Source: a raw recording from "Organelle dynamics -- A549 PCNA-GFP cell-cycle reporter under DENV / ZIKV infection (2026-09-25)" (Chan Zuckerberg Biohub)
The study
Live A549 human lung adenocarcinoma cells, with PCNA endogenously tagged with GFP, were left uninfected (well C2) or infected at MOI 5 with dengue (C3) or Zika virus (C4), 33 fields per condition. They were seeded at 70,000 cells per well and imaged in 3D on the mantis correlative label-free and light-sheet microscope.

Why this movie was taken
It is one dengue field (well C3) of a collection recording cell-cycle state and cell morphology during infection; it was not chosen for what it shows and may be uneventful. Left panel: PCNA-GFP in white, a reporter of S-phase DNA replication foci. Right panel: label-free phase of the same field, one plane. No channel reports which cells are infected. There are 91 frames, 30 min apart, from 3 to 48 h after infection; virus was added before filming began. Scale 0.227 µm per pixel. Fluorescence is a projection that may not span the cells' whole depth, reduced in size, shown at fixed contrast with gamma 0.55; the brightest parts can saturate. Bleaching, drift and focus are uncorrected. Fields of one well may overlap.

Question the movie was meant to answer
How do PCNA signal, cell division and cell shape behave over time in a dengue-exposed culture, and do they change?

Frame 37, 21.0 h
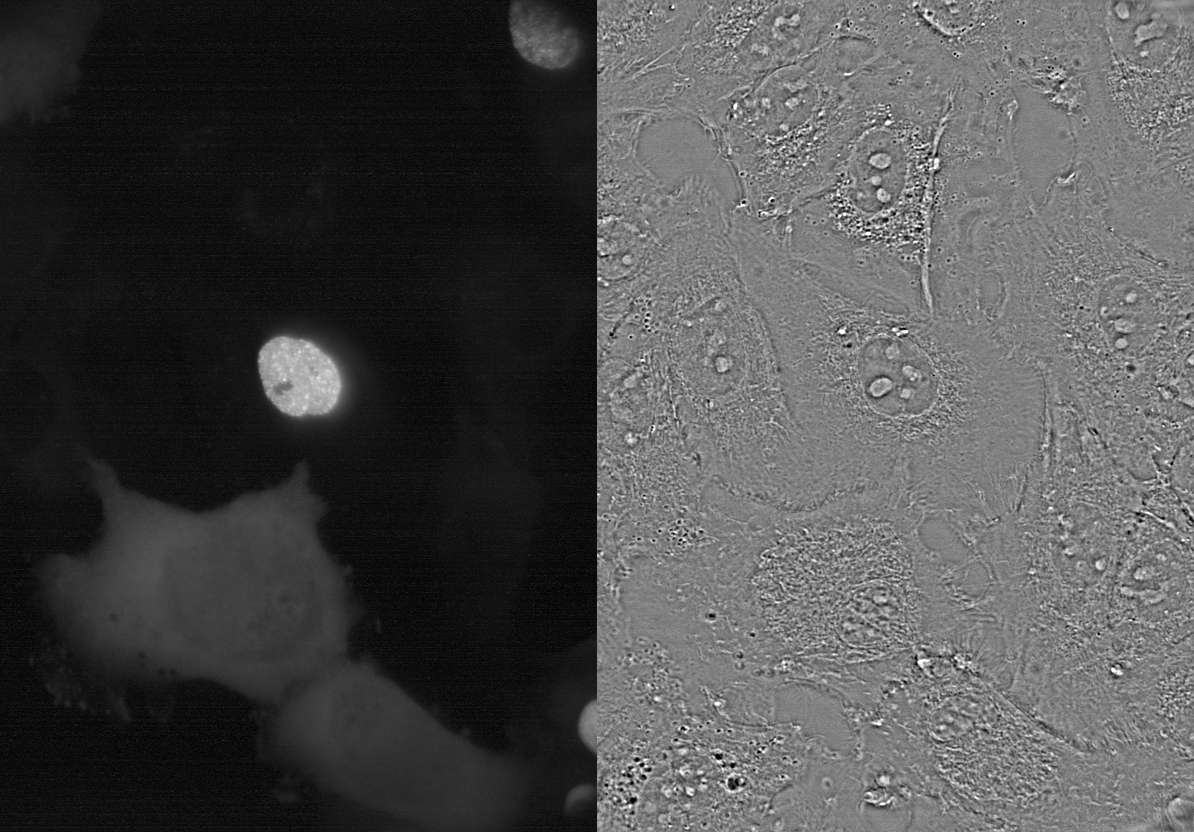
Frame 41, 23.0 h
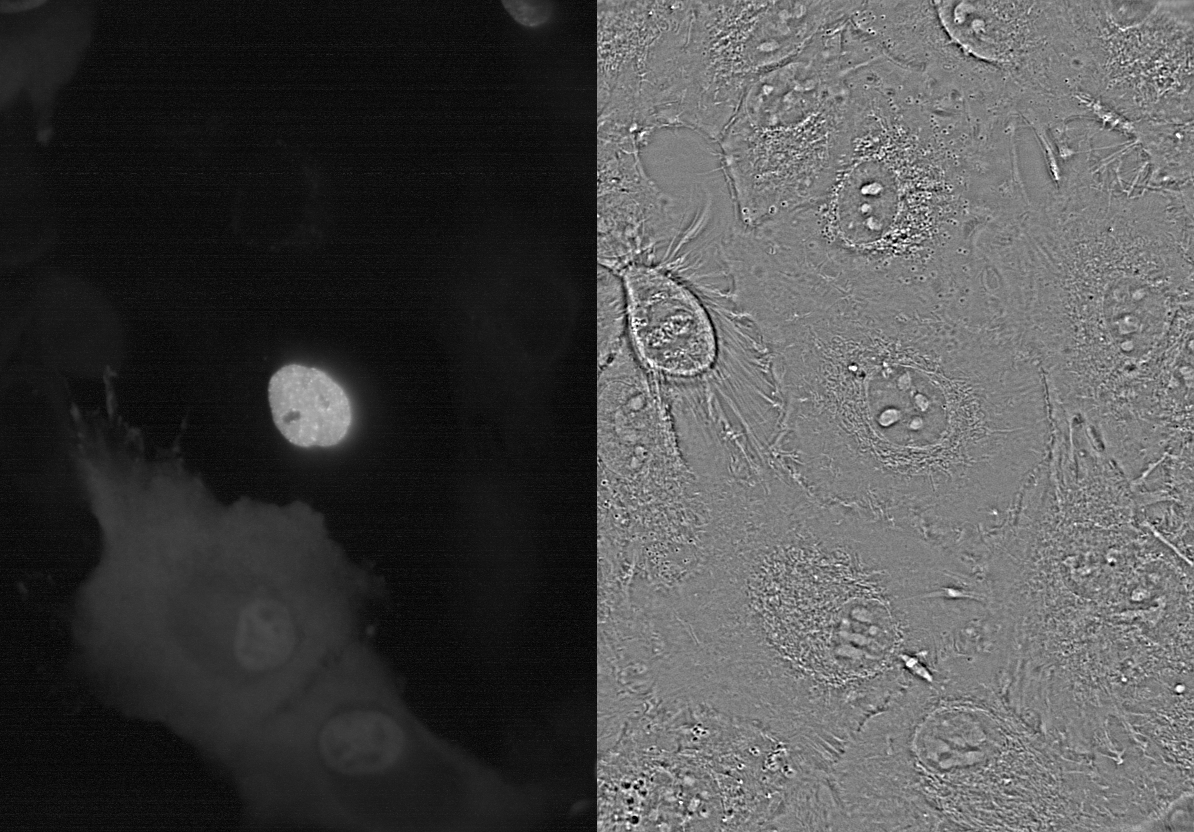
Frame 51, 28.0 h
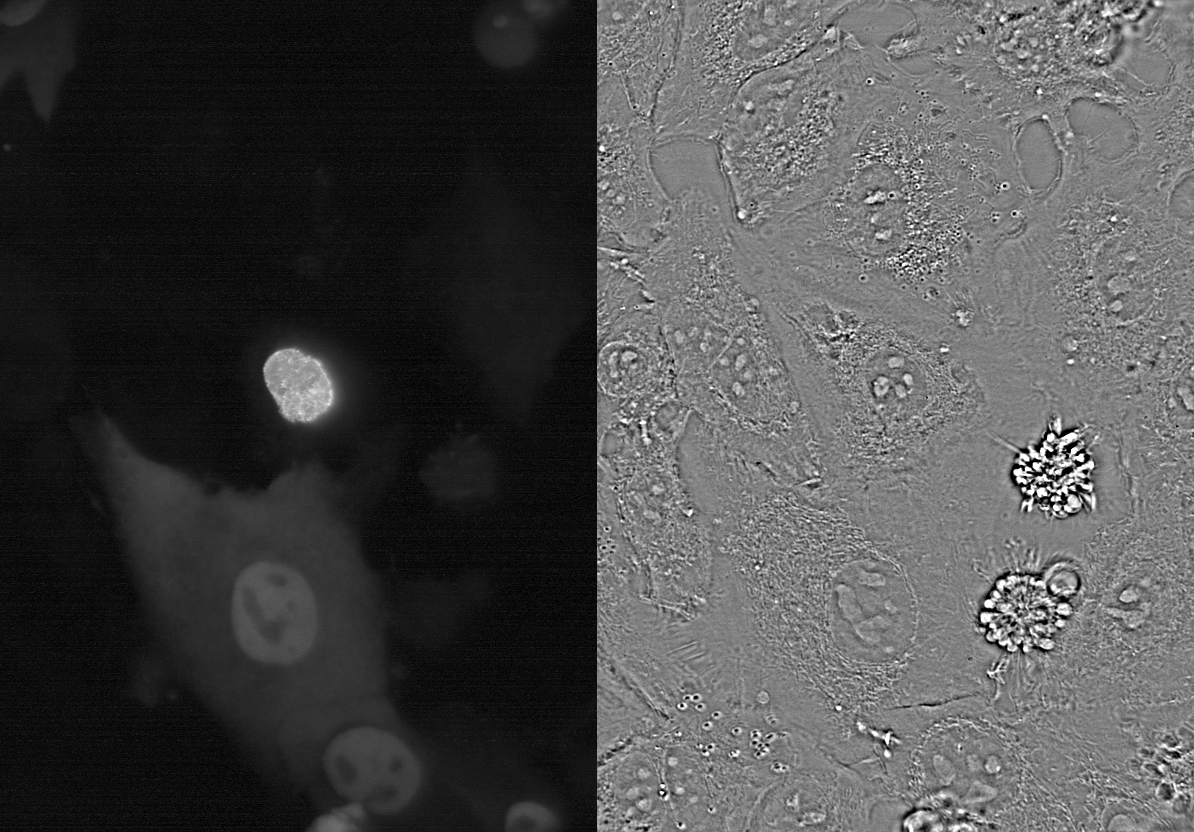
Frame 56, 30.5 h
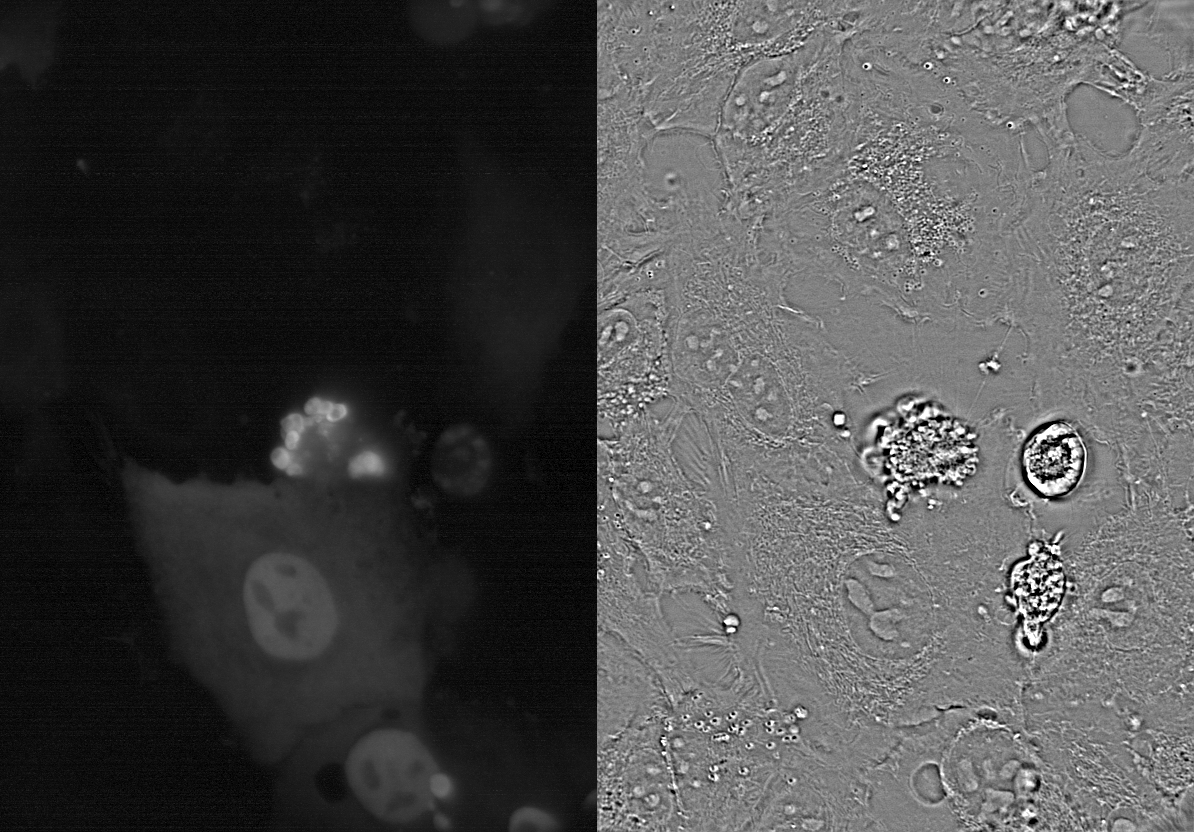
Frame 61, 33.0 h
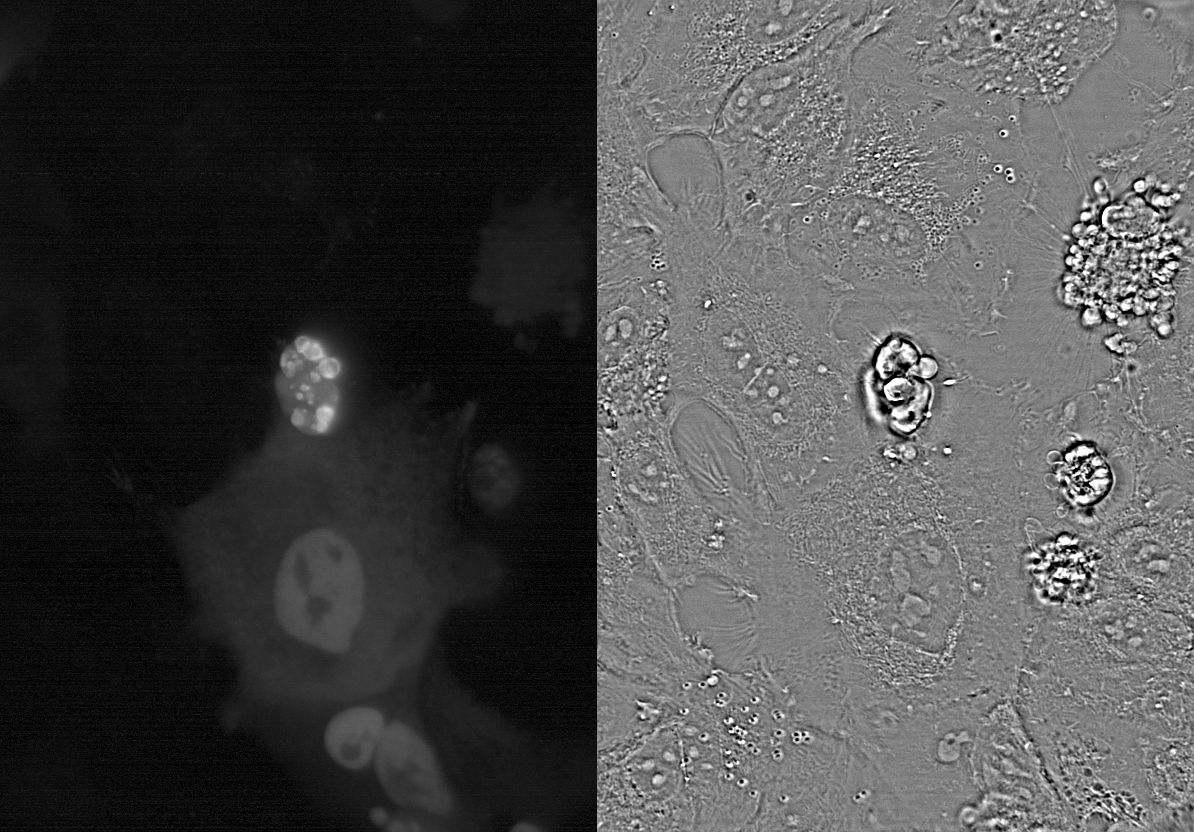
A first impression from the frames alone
Daughters retain much cytoplasmic PCNA for many hours after division. Seen: the mother cell, in S and in G2, had a bright nucleus and almost dark cytoplasm. Its daughters enrich nuclear PCNA by 23 h, but the nucleus stays only modestly brighter than the cytoplasm to 33 h in the lower daughter and 41.5 h in the upper. The upper-edge cell of this movie cleared its cytoplasmic PCNA within about 4 h of respreading and then entered S. Known: flavivirus proteases are reported to act on nuclear pore proteins. Inference: nuclear import or retention may be incomplete in these daughters, which could help explain why they never replicated. Alternatives are prolonged G1 or quiescence with less nuclear retention, thicker cytoplasm in the projection, or clone-to-clone differences.

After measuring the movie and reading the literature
Slow PCNA return after division, also without virus
After a large cell in a dengue-exposed culture divided, its daughters kept most of the replication protein PCNA in the cytoplasm for many hours, but two uninfected daughters did the same for 9 to 13 hours and one of them then began copying its DNA, so the pattern does not show that the virus blocks nuclear entry.

When the nuclear envelope breaks down, PCNA spills into the whole cell and must return to the daughters' nuclei. The reader saw that in this dengue field both daughters of a large flat cell kept bright cytoplasm for hours, and suggested that the virus may impair import or retention.

What is untested comes first: no channel marks infection, and nucleoporins, import rate and 3D concentration could not be measured. Cause is therefore inference throughout.

The observation holds in 2 of 2 daughters. The upper daughter's nucleus-to-cytoplasm ratio reaches 2.0 by 4 h after birth and is 2.1-2.3 at 8-12 h, whichever ring or background is used. The lower lies between 2.3 and 4.3 depending on the ring. The pair hold about a third of their PCNA-GFP in their nuclei at 7-9 h, and total signal is roughly conserved through mitosis, so the protein stayed in the cytoplasm and was not lost.

The viral reading is not supported. In an uninfected movie, both daughters of one division sit near 2 at 9-13.5 h, by a measure that tends to overstate the ratio, and one shows replication foci by about 12 h. Six of six other late-born uninfected daughters are at 2.7-4.6 at about 8 h. The uninfected pair also has a PCNA-poor area beside a bent nucleus, so that cue does not mark infection. In the dengue well, 4 of 6 daughters with usable outlines were at 6.0 or more at 8 h. Import clearly ran in the upper daughter, whose nuclear signal times area grew about 2.7-fold. The upper-edge cell was a poor reference, being on its way into S.

Some measurements go the other way. Six of six early-born uninfected daughters reached 6.7-10.6 at 8 h; four had S-like texture, two did not. No control born close to the main pair's time was measured. An uninfected pair with similar total PCNA kept rising while the main pair stayed flat. No low-ratio control was followed past 15 h. A small viral effect on one cell is thus not excluded.

The projection can shift such ratios by weighting thick regions, and the upper nucleus is unusually large; the nuclear share is less affected but is still low. Gamma and saturation do not explain it. Release of PCNA at mitosis is known (PMC5464964); its slow, variable return in A549 daughters is all that is left as new. The deciding test is a 3D nuclear share matched for birth time, with infection stain and an independent import reporter.

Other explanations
1. Virus-linked loss of import or retention: about 0.08. Untested first: no infection label, no nucleoporin stain, no independent import reporter, none obtainable here. For: points (a)-(c) above; DENV2 and DENV4 reduce Nup62, Nup98 and Nup153 at 24 hpi in Huh-7 (PMC7354628). Against: 2 of 2 uninfected daughters equally low; import ran for 7 h; of 6 dengue-well daughters with usable outlines at +8 h, 4 were at 6.0 or above, including the early-born edge cell; a PCNA-poor oval beside an indented nucleus, which could suggest infection in the main upper daughter, is also present in the uninfected pair.

2. Geometry: large flat cell, projection mixing thickness and concentration: about 0.1 as main cause, likely contributory. For: nuclear area about 7400 px versus about 3000-5000 in control daughters; roughly conserved totals fit a summing projection. Against: the pair's nuclear share, less thickness-sensitive, is also low (35% at +9 h; c6 44% at +8 h).

3. Display, saturation or bleaching: about 0.01. Within-frame ratio, linearised; shifts of background change 2.1 only to 2.3. High ratios (above about 15) are unreliable.

4. Early death or leaky nucleus: about 0.01. Low ratio starts at birth, 20 h before death.

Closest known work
PMC5464964 (opened, passages), nearest: endogenous mRuby-PCNA redistributes to the cytoplasm after nuclear envelope breakdown; expression peaks at G1/S; nuclear level falls on cell-cycle exit in primary and non-transformed cells, not HeLa. Same: release at mitosis and link to proliferative state. Differs: no lasting cytoplasmic pool in daughters in the passages read, no virus. Left as new: only the hours-long, variable return in A549 daughters, present without virus.
PMC7354628 (opened, passages): DENV and ZIKV NS2B3 alters nucleoporins in Huh-7, fixed cells and blots, MOI 3, 12-48 h; mentions kidney-shaped ZIKV nuclei. No PCNA or daughter-cell result in the passages read.
PMC13392929 (not opened; opening): review of NS3 protease substrates.
PMC5069676, PMC3501000, PMC7377826 (not opened; openings): cytosolic PCNA in leukaemia cells, neutrophils, osteoclast differentiation; not mitotic carry-over.

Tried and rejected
- My first reading that the upper daughter lay below every control: overturned by the uninfected pair in checks.
- Perinuclear oval and bent nucleus as a sign of infection: rejected, also in that uninfected pair.
- Nuclear shares in a check: wrong mask index, redone in a check.
- Outlines failed for the main mother, o3 low pair, parts of o3 top2, z9 p1/p2 and b (touching nuclei), and for frames 62-71 of the right and 62-65 of the top c6 daughter; the c7 e daughters were too young and rough. Not relied on.
- PCNA degraded: rejected by conserved totals. Import failed outright: rejected by rising nuclear signal.

